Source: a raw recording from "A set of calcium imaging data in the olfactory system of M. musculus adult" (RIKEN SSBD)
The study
In vivo two-photon GCaMP imaging of the adult mouse olfactory system, from sensory neurons to mitral/tufted cells, comparing activity during nasal airflow (natural breathing, artificial sniffing or continuous flow) and during odors at several dilutions.

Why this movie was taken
It is one recording of that collection, with benzaldehyde 1:100000 under continuous airflow; a companion uses periodic artificial sniffs. Odor, dilution and airflow are inferred from file labels; the odor itself may be pulsed. The signal is from olfactory bulb mitral/tufted cells (dendrites in glomeruli, inferred); GCaMP variant not recorded. Both panels show the same 509 x 24 µm strip, 0.66 µm per pixel. Top: gray fluorescence, fixed contrast, lightly smoothed. Bottom: blurred dF/F against the 41-46 s mean: black no change, red +30%, yellow +80%, white +150% or more, blue -25%, cyan -50%. The 188 frames, 0.106 s apart, each average 3 scans and cover 41.0-60.8 s of a 315 s recording. Stimulus times are not recorded; the first of six presentations is inferred at about 48 s from other trials' signal timing. No motion or bleaching correction. The recording was not chosen for its content and may be uneventful.

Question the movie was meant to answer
Does mitral/tufted calcium signal change around the inferred odor time under continuous airflow and, if so, where, when and in which direction?

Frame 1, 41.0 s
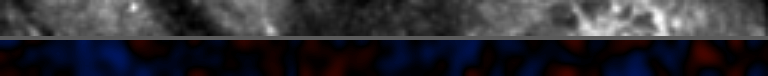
Mitral and tufted cells are the olfactory bulb's output neurons, and this strip probably cuts through their apical dendritic tufts inside several glomeruli. Each glomerulus gathers the axons of sensory neurons that share one odorant receptor. Those axons release glutamate onto the tufts, and the resulting depolarization and spiking let in calcium, which GCaMP reports. Periglomerular and granule interneurons inhibit the same cells, so an odor can lower their calcium as well as raise it. Olfactory sensory neurons can also respond to the mechanical force of airflow, so continuous flow may provide steady drive with no inhalation rhythm to time it. The experiment asks whether dilute benzaldehyde changes mitral/tufted activity on top of that background.

About 7 s before the inferred odor, the cells appear to be at baseline. GCaMP fills finely textured neuropil patches separated by dim gaps, probably vessels or spaces between glomeruli. One brighter meshwork surrounds dark, rounded holes, which could be unlabelled juxtaglomerular cells or capillaries; its brightness may reflect indicator level or dendrite density rather than activity. The relative change is weak, patchy and of both signs, and ignores the patch borders, as expected from noise and minor fluctuations; no glomerulus stands out as active.

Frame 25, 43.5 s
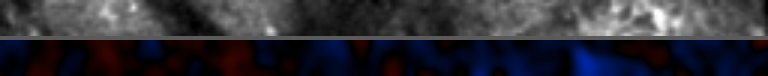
The mitral and tufted cells remain at baseline, with no sustained change in calcium about 4 to 5 s before the inferred odor. Tuft regions drift weakly above and below their mean and reverse within about half a second. The bright meshwork dips, recovers and dips again, now mostly along its edge beside a dark gap. There, a slight tissue shift could mimic falling calcium, so this is not good evidence of inhibition.

Some fluctuations briefly fill one neuropil patch, as when the patch flanking the meshwork rose while a distant one fell, so my remark that they ignore patch borders was too strong. Tufts in one glomerulus share sensory input and are electrically coupled, so small spontaneous or airflow-driven events could be shared among them, but noise or movement could explain these too. Because this period also defines the reference, changes must average near zero, and a steady drive from continuous airflow would be hidden in it.

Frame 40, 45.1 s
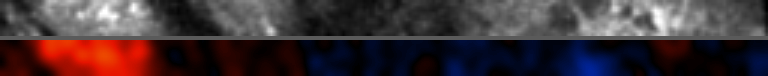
The mitral and tufted cells of one glomerulus have probably just fired a synchronized burst. Across a whole neuropil patch, tuft calcium jumps from about 9% below its mean to about 30% above it (40% in the strongest part) within 0.2 s, and the rise stops near the dark gap that borders the patch. The patch's fine texture brightens in place, so tissue movement is an unlikely cause. This is far larger than the earlier flicker. The neighbouring glomerulus rises with the first step, to about 11%, but falls back as the burst peaks, so the trigger may be partly shared even though only one glomerulus fires strongly.

In other work, glutamate from external tufted cells excites mitral cells extrasynaptically, steeply so when the tufted cells burst (PMC6709216); with electrical coupling among tufts, this can recruit a glomerulus's cells together. The trigger here could be spontaneous bursting or airflow-driven sensory input. The rise comes about 3 s before the inferred odor, so an odor response is less likely, though that timing is uncertain. How long it lasts is not yet known.

Along the meshwork edge the signal reverses from dip to rise and back, which still favours slight movement over inhibition.

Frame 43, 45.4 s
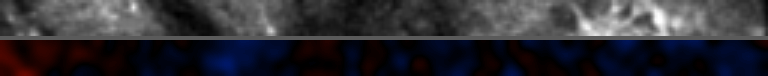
The glomerulus's burst has ended, and its mitral and tufted tufts have cleared the calcium they took in. The signal falls from about 30% above the mean to 17% within 0.1 s, fades further, and is near zero by about 0.3 s. It dims in place across the whole patch without spreading to a neighbour, which supports a brief event shared by the cells of one glomerulus.

Such a quick return argues against prolonged firing. Once spiking stops, calcium channels close and pumps and exchangers remove the calcium; GCaMP's own unbinding probably slows the visible fall, so the burst itself may have been even shorter. Feedback inhibition from periglomerular and granule cells could have helped end it, but calcium does not drop clearly below baseline here to show this.

The adjacent patch dips slightly at the end, no more than earlier flicker, so lateral inhibition cannot be claimed. A transient this brief, before the inferred odor, still looks more spontaneous or airflow-driven than odor-evoked.

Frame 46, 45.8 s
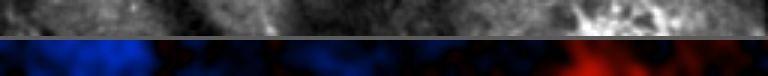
The mitral and tufted tufts of the glomerulus that just burst now drop below baseline calcium, probably as a pause in their ongoing firing. The patch passes through zero and falls over about 0.2 s to roughly 13% below its mean, dimming almost throughout while the neighbouring patch mostly stays near baseline. My last note saw no such undershoot; it has now appeared, which makes feedback inhibition from periglomerular and granule cells, or calcium-activated potassium current, more plausible as the burst's aftermath. The fall suggests these cells had standing activity to lose, perhaps driven by the airflow, but it is only a little deeper than the 9% dip just before the burst.

The meshwork does the opposite. Its calcium signal rises first at the edge beside the dark gap, then begins to spread inward, averaging about 15% at the edge and reaching 20-25% at its strongest, with its holes still in place. That could be a separate glomerulus activating, but the start at that edge, with opposite changes at the strip's two ends, could also reflect a slight tilt or focus shift of the tissue. Neither change has yet been seen to last.

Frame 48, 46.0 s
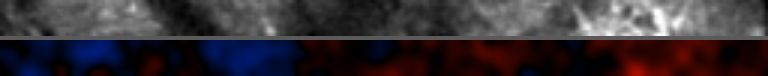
The glomerulus that burst is coming back toward baseline, so the pause in its mitral and tufted cells was probably short. Its tuft calcium dips a little further in one part at 45.9 s, then recovers unevenly: by 46.0 s much of the patch is near zero, with only weak deficits left. Such brevity fits a transient inhibitory or potassium-current aftermath, but also a passing tissue shift, so the undershoot is weaker evidence of inhibition than I suggested.

The neighbouring patch now falls about 7% below its mean. Lateral inhibition through short-axon or granule cells is possible, but the dip follows the burst by more than half a second and is no larger than earlier flicker.

The meshwork's rise fades at its edge and persists more weakly inside, while low positive signal crosses several patches and dim gaps. That breadth favours a slight focus change over one glomerulus activating, though weak shared drive remains possible.

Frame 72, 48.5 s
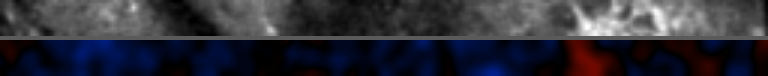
The mitral and tufted cells of the glomerulus that burst and of its neighbour probably become weakly active together at 46.5-46.6 s, well before the inferred odor. Tuft calcium rises about 11% in the first and 8-13% in the second, filling both patches, with little change in the dim stretch beyond, and is gone by 46.8 s. Two adjacent glomeruli can thus share a small spontaneous or airflow-driven event, or a brief focus change could brighten both.

No glomerulus then shows a sustained response by 48.5 s. Either the odor has not yet reached the sensory neurons, given the uncertain timing, or this dilution drives these glomeruli too weakly to detect so far. The glomerulus that burst wavers by less than about 10%: low around 47.2-47.4 s, slightly high at 47.7-48.1 s, low again at 48.3 s. The first of these dips follows the shared rise by about 0.6-0.8 s, much as the earlier undershoot followed the burst, but the neighbour is slightly raised at that moment, and two such pairings do not establish post-burst inhibition.

The meshwork's earlier rise had gone by 46.4 s. Now its edge brightens again while weak dips cross both neuropil and dim gaps, probably a slight tissue or focus shift rather than odor-evoked excitation and suppression.

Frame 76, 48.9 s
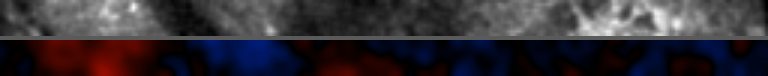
The mitral and tufted cells of the glomerulus that burst earlier are probably beginning to fire together again. Their tuft calcium stays slightly below its mean until 48.8 s, then within one frame rises to about 10% above it, nearly 20% in places. The patch's fine texture brightens in place and the rise stops near the dark gap, much as in the 45.1 s burst, so shared activation is more likely than tissue movement. The rise falls about 0.9 s after the inferred odor onset, so benzaldehyde could be driving it. But the same glomerulus burst before the odor, so one frame cannot separate a response from another spontaneous or airflow-driven event.

The neighbouring glomerulus dips about 8-11% from 48.6 s, is deepest at 48.8 s and partly recovers by 48.9 s. Because the dip comes before the burst glomerulus's rise, lateral inhibition triggered by that rise cannot have started it; reduced drive or slight movement remains possible. The meshwork edge flickers without a sustained change.

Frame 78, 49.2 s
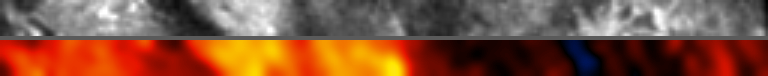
The mitral and tufted cells of several glomeruli are now being excited almost together, the first change here that looks like an odor response. The glomerulus that burst earlier climbs to about 37% above baseline. Its neighbour swings from a dip to about 25% within one frame, then reaches about 65%, so that dip was not lasting suppression. The dim stretch beyond it rises fastest at first, to about 35%, then about 60%. It brightens throughout and stops at a sharp border, so it probably holds another glomerulus with low resting fluorescence rather than a gap. Its relative change is understated most, because the detector offset is a larger share of its dim signal.

Shared sensory input arriving about 1 s after the inferred onset explains this better than the mainly single-glomerulus burst at 45.1 s, although an airflow change could also do it. Tissue past the border rises only about 5%, as expected if receptor types differ in benzaldehyde sensitivity. Beyond the meshwork, neuropil starts to rise in the same frame, to about 15% and 25% in places, so a further, separate glomerulus may be joining. The narrow dip at the meshwork edge could still reflect slight movement.

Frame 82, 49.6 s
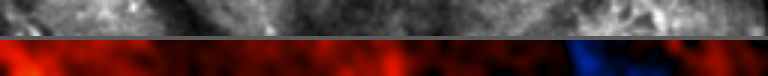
The excited glomeruli peak together and then switch off nearly as fast as they came on, so their mitral and tufted cells probably fired one brief, synchronized volley. At 49.3 s tuft calcium in the neighbouring glomerulus reaches about 80% above baseline, and in the dim one about 65%. Both fall to roughly 30% by 49.5 s and to 10-15% by 49.6 s. The glomerulus that burst earlier holds near 40% until 49.4 s, then fades more slowly. The thin processes at its far end peak about 0.1 s later than the neighbour, at 80-95% in the brightest part, and still stand about 35% up there by 49.6 s.

The near-common shut-off suggests that shared drive waned or that periglomerular and granule cells cut it short. Continuous odor need not produce such a short pulse, so benzaldehyde remains likely but unproven.

Neuropil beyond the meshwork rises and falls with the volley, averaging 27% at its peak (about 40% in places) and 10% by 49.6 s. This timing makes a further responding glomerulus likelier than movement. The dip between them, at the meshwork edge, averages about 10% and outlasts the volley. Inhibition is now somewhat more plausible, but this edge has dipped as far before.

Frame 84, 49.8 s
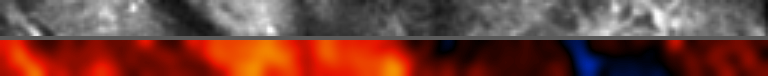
The mitral and tufted cells of two glomeruli fire together again, only about half a second after the first volley peaked. Tuft calcium in the neighbouring glomerulus and the dim one first creeps to about 20% above baseline at 49.7 s, then jumps within one frame to about 45% and 37%. The neighbour's neuropil brightens in place, and the rise still ends at the sharp border beyond the dim glomerulus.

The glomerulus that burst earlier lags: it has only begun to climb, from about 12% to 19%, while the brightest thin processes at its far end stay near 50%, having changed little since 49.7 s. So the first shut-off was a pause, not the end of drive to these glomeruli. Continuing odor input, chopped into bursts by external tufted cells and inhibitory feedback, could produce this. Two volleys do not establish a rhythm, and pulsed odor or fluctuating airflow remains possible.

The meshwork-edge dip persists at about 7-10% but stays narrow, so it could be inhibition or slight displacement.

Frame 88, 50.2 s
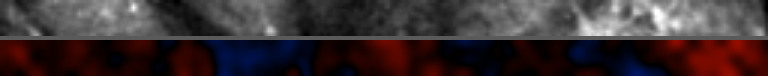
The second volley peaks and shuts off like the first, so the mitral and tufted cells of these glomeruli are probably being driven in short, shared bursts. Tuft calcium peaks at 49.9 s, about 0.6 s after the first peak, but lower: about 58% above baseline in the neighbouring glomerulus and 43% in the dim one. It falls to 10-15% by 50.1 s. By 50.2 s the neighbour is slightly below its mean, whereas after the first volley it stayed above. Feedback inhibition or calcium-activated potassium current could deepen this pause, but a dip this small matches earlier flicker.

The glomerulus that burst earlier joins too, near 26%, and the brightest thin processes reach about 70%. Each site thus reaches roughly 60-75% of its own first peak, as expected if one shared drive weakened. Sensory adaptation or a weaker second odor pulse could do this.

Neuropil beyond the meshwork also rises again, to about 20%, at 49.9-50.0 s, and fades more slowly, still 12% up at 50.2 s. Repeating with both volleys, this is probably another responding glomerulus rather than movement. In the companion recording with artificial sniffs every 0.6 s, the same tufts also respond in two peaks about 0.6 s apart at these times, so a stimulus-timed drive is likelier than chance bursting.

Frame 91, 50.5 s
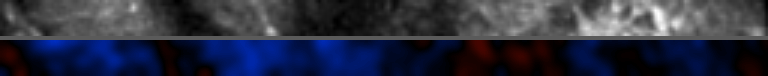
The mitral and tufted cells of the activated glomeruli now fall quiet together and drop below their resting calcium. The dip begins in the neighbouring glomerulus, spreads through the dim one by 50.4 s, and covers most of the glomerulus that burst earlier by 50.5 s, reaching about 12% below the mean in the first and 8% in the others. It largely stops at the dim glomerulus's far border, beyond which the tissue stays near or slightly above baseline. No single dip is deeper than earlier flicker, but following the volleys in the same glomeruli, in sequence, and lasting about 0.3 s, it fits a real pause in standing activity better than flicker or movement. Feedback inhibition or calcium-activated potassium current could cause it, as could weaker sensory drive.

A third volley at the previous 0.6 s spacing would have peaked about now, but none appears, so the bursting has stopped or lost its rhythm.

Neuropil beyond the meshwork falls from about 12% to baseline, ending a response that outlasted the others by only 0.2-0.3 s. The weak dips across the meshwork remain ambiguous.

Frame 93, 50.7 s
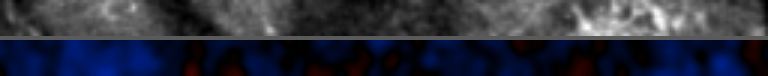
The pause is ending in the two glomeruli that fired most strongly, but not in the one that burst earlier. Tuft calcium in the neighbouring glomerulus and the dim one recovers from about 8-12% below the mean to roughly 5% below at 50.6 s, then to near zero with mixed signs by 50.7 s. Their mitral and tufted cells have probably regained their standing activity, but they do not rebound into a third volley.

The glomerulus that burst earlier stays about 10% low, and the thin processes at its far end slip slightly below baseline. Its volleys were the smaller ones yet it stays down longest, so a pause scaled to each glomerulus's own firing is less likely than I implied. Lateral inhibition or reduced sensory drive is possible, but this glomerulus also dipped before the odor.

Tissue past the sharp border settles from slightly raised to around baseline, and the meshwork only flickers.

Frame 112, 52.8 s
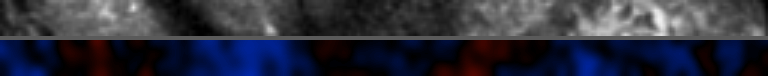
The mitral and tufted cells show no third strong volley, and none of the excited glomeruli shows sustained activity. Instead, standing activity probably stays slightly reduced for a second or so. The neighbouring glomerulus, after touching baseline at 50.7 s, dips again to 10% low at 50.9 s and is back by 51.2 s. The dim one then sits about 6% below its mean from 51.1 to 51.7 s, lower over such a span than at any time before the odor, and recovers by 51.8 s. The response was therefore two volleys, about 1 to 2 s after the inferred onset, with a weak aftermath. The odor pulse may have ended, or sensory adaptation and local inhibition may have stopped continuing odor from driving them; slow bleaching could add to the deficit.

The glomerulus that burst earlier tends to stay low longest. Its tuft calcium nearly recovers by 51.0 s, averages about 6% below its mean through 51.2-52.2 s with dips near 10% at 51.4 and 52.0 s, then rises about 8% at 52.6 s. This could be weak lingering suppression, but the dips resemble those before the odor.

The neighbouring glomerulus is about 11% below its mean at 52.8 s, too brief so far to show inhibition. The meshwork only flickers.

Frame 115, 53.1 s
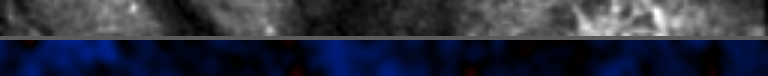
The mitral and tufted cells stay near resting activity, with no further volley and no clear response about 5 s after the inferred odor onset. The neighbouring glomerulus recovers from about 11% below its mean at 52.8 s to within a few percent of it by 53.1 s, so its dip was brief. Tuft calcium in the glomerulus that burst earlier slips from slightly raised in places to about 7% low, and the dim glomerulus falls by a similar amount. These shifts are about the size of the earlier flicker.

What differs is that nearly the whole strip now sits slightly below its pre-odor mean, including the tissue past the sharp border, where a weak rise fades. Standing activity may have eased across many glomeruli, perhaps through weaker airflow drive or broad inhibition. But a deficit this shallow that ignores glomerular borders could equally come from uncorrected bleaching or a slight focus change, so it is not evidence of odor-evoked suppression.

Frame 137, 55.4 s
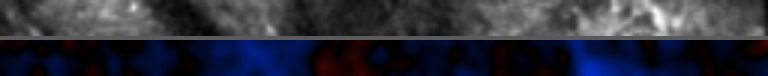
The mitral and tufted cells show only weak, unsynchronized activity with no volley, so nothing suggests a late odor response 5 to 7 s after the inferred onset. The clearest event is in the glomerulus that burst earlier: tuft calcium falls to about 13% below its mean at 54.7 s, then climbs to about 10% above it (up to 18% in places) at 55.1-55.2 s and is back at baseline by 55.4 s. The rise fills the patch and stops at the dark gap, so it may be a small spontaneous or airflow-driven burst after a pause. Its neighbour does not follow: it is about 6% up at 53.9 s, near its mean during the pause, and about 8% low by 55.4 s. Glomeruli moving separately fit independent changes in standing activity, though slight movement could produce swings this small.

The strip-wide deficit at 53.1 s gives way to mixed signs by 53.5 s, so bleaching, which would not reverse, cannot explain that dip alone. A mild negative bias remains, and slow bleaching could contribute to it. The meshwork edge, within a few percent of baseline at 54.7 s, dips about 12% by 55.4 s, no more than before the odor.

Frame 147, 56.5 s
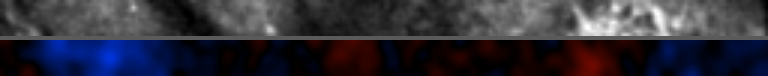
The mitral and tufted cells stay in weak fluctuation, with no volley and no sign of a late odor response about 8 s after the inferred onset. In the glomerulus that burst earlier, tuft calcium is about 7% low at 55.9 s, slightly raised at 56.1 s, then falls to about 13% low across most of the patch by 56.5 s. A brief pause in standing activity could do this, but no strong burst precedes it.

The meshwork edge moves oppositely: about 14% low at 56.1 s and 10% up at 56.5 s. The same pairing appeared at 45.8 s. Though weak and not present in every frame, it keeps a slight tissue tilt or focus shift possible, so I should trust the post-burst undershoot at 45.8 s still less as evidence of inhibition. Reciprocal activity between such distant glomeruli is possible but less simple.

The neighbouring glomerulus returns to near baseline, and the dim one is only about 3% up, within earlier flicker.

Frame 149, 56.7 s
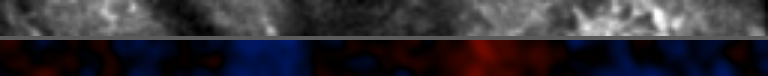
The mitral and tufted cells stay in weak fluctuation, with no volley almost 9 s after the inferred onset. Tuft calcium in the glomerulus that burst earlier recovers from about 13% below its mean to near zero with mixed signs within 0.2 s, so its latest dip was brief and not sustained suppression. The rise at the meshwork edge fades over the same two frames, which fits the opposed changes at these distant sites being a passing tilt or focus shift, although independent fluctuations could coincide.

The neighbouring glomerulus now slips slightly, about 5% low and up to 10% in part, while the dim one beside it stays near baseline. The tissue past the sharp border, which barely responded to the volleys, climbs over two frames to about 7% above its mean, and 10-14% near that border. The same band rose as much at 42.6-42.8 s, before the odor. This could be a small rise in its own spontaneous or airflow-driven activity, but it is within earlier flicker and has not yet lasted.

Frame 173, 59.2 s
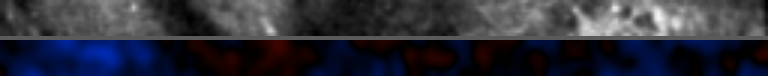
The mitral and tufted cells of the glomerulus that burst earlier probably pause their standing activity briefly and repeatedly, while no volley appears up to 11 s after the inferred odor onset. Its tuft calcium falls to about 13% below its mean across most of the patch at 57.9 s, is near baseline at 58.4 and 58.8 s, and is about 10% low by 59.2 s. The neuropil dims in place each time. The meshwork edge does not rise during either dip, so the opposed pairing I used to favour a tilt or focus shift is not a general explanation. A whole-patch focus change still remains possible, and these dips do not establish a rhythm.

The neighbouring glomerulus is about 8% low at 58.2 s, when the first has already recovered, and near baseline by 59.2 s, so it does not share the pauses. Tissue past the sharp border loses its small rise by 57.5 s, making sustained late excitation there unlikely. The meshwork edge dips and recovers, still ambiguous.

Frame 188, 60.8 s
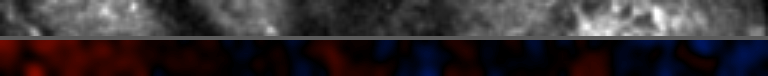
The mitral and tufted cells of two glomeruli probably become briefly active, one after the other, about 12 s after the inferred onset. Tissue past the sharp border, which rose only 5-10% during the volleys, reaches about 15% at 60.2 s, with a narrow band near 30% where fine processes brighten. The rise stops at the dark gap before the meshwork and is gone by 60.8 s. This makes a weak spontaneous or airflow-driven event there more plausible than I thought at 56.7 s.

The glomerulus that burst earlier recovers from its dip by 59.7 s, falls again to about 12% low at 60.1 s, then climbs to about 22% above its mean at 60.6 s and is down to 7% by 60.8 s. It may be firing a smaller burst after a pause, perhaps as rebound. Its neighbour dips only weakly, about 7%, starting before that rise, so lateral inhibition is unsupported.

Neither event recruits the whole group, so the paired volleys at 49.2-50 s remain the best odor-response candidate, though still unproven from one presentation.

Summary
Mitral and tufted cells receive glutamate from sensory axons in glomeruli, while periglomerular and granule cells inhibit them; GCaMP reports the resulting calcium in their probable dendritic tufts. For several seconds the cells mostly fluctuated weakly around baseline. At 45.1 s one glomerulus fired a probable burst (about 30% above its mean, over in about 0.3 s), its neighbour joining only weakly at the start; the two rose together by about 10% at 46.5-46.6 s. About 1 s after the inferred odor onset, that glomerulus, its neighbour and a dim one beyond rose almost together, peaking at 49.3 s near 40%, 80% and 65%. All peaked again at 49.9 s at roughly two-thirds of those values, and neuropil beyond the meshwork followed both volleys at 20-27%. The three fell about 8-12% below their means by 50.5 s, and the dim one stayed about 6% low until 51.7 s. No further strong volley was seen. The first glomerulus dipped repeatedly, with small rises at 55.1 and 60.6 s; tissue past the dim one rose at 60.2 s. Shared sensory drive probably started the volleys; inhibition or potassium currents may have shaped them.

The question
Partly answered. Calcium clearly changes near the inferred odor time: it rises at 49.2-49.3 s and again at 49.8-49.9 s in three adjacent glomeruli, ending at a sharp border, and more weakly in separate neuropil beyond the meshwork; tissue between rises only 5-10%. The main direction is up, in two brief volleys rather than a sustained plateau. Sizes are understated, most in dim tissue, because detector offset is not removed. A shallow dip follows, no deeper than pre-odor flicker but longer in the dim glomerulus; slow bleaching may contribute. Meshwork-edge dips are unconvincing because they match earlier ones. The companion with artificial sniffs shows the same tufts responding at the same times, which supports a stimulus-timed odor response, but stimulus times are missing and there is no odor-free control, so the cause remains unproven.

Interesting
1. Two volleys came about 0.6 s apart under continuous airflow, at the same times as in the companion sniffed every 0.6 s. Before the odor, the companion's tufts fluctuate at the sniff rate, about 1.7 Hz; these do not. Pulsed odor delivery is therefore a good candidate, with local bursting less likely. I am confident of the two volleys, not of their pacing. Record odor concentration, respiration and airflow across all six presentations, then block glutamate receptors or gap junctions locally.

2. One glomerulus burst nearly alone at 45.1 s, responded less than its neighbours and dipped repeatedly later. It may have high spontaneous or airflow-driven activity that limits its odor response. The burst is fairly certain, the interpretation a guess. Compare odor-free flow, no flow and naris closure, and image its sensory axons.

3. Thin processes at that glomerulus's far end reached 80-95% in the first volley and about 70% in the second, while the main patch averaged about 40% and 26%. They could belong to another glomerulus or to separately driven tufts, though weaker out-of-focus background could also raise their relative change. The difference is moderately certain, their identity unknown. Trace them in a z-stack with sparse labelling, and test whether the difference repeats.

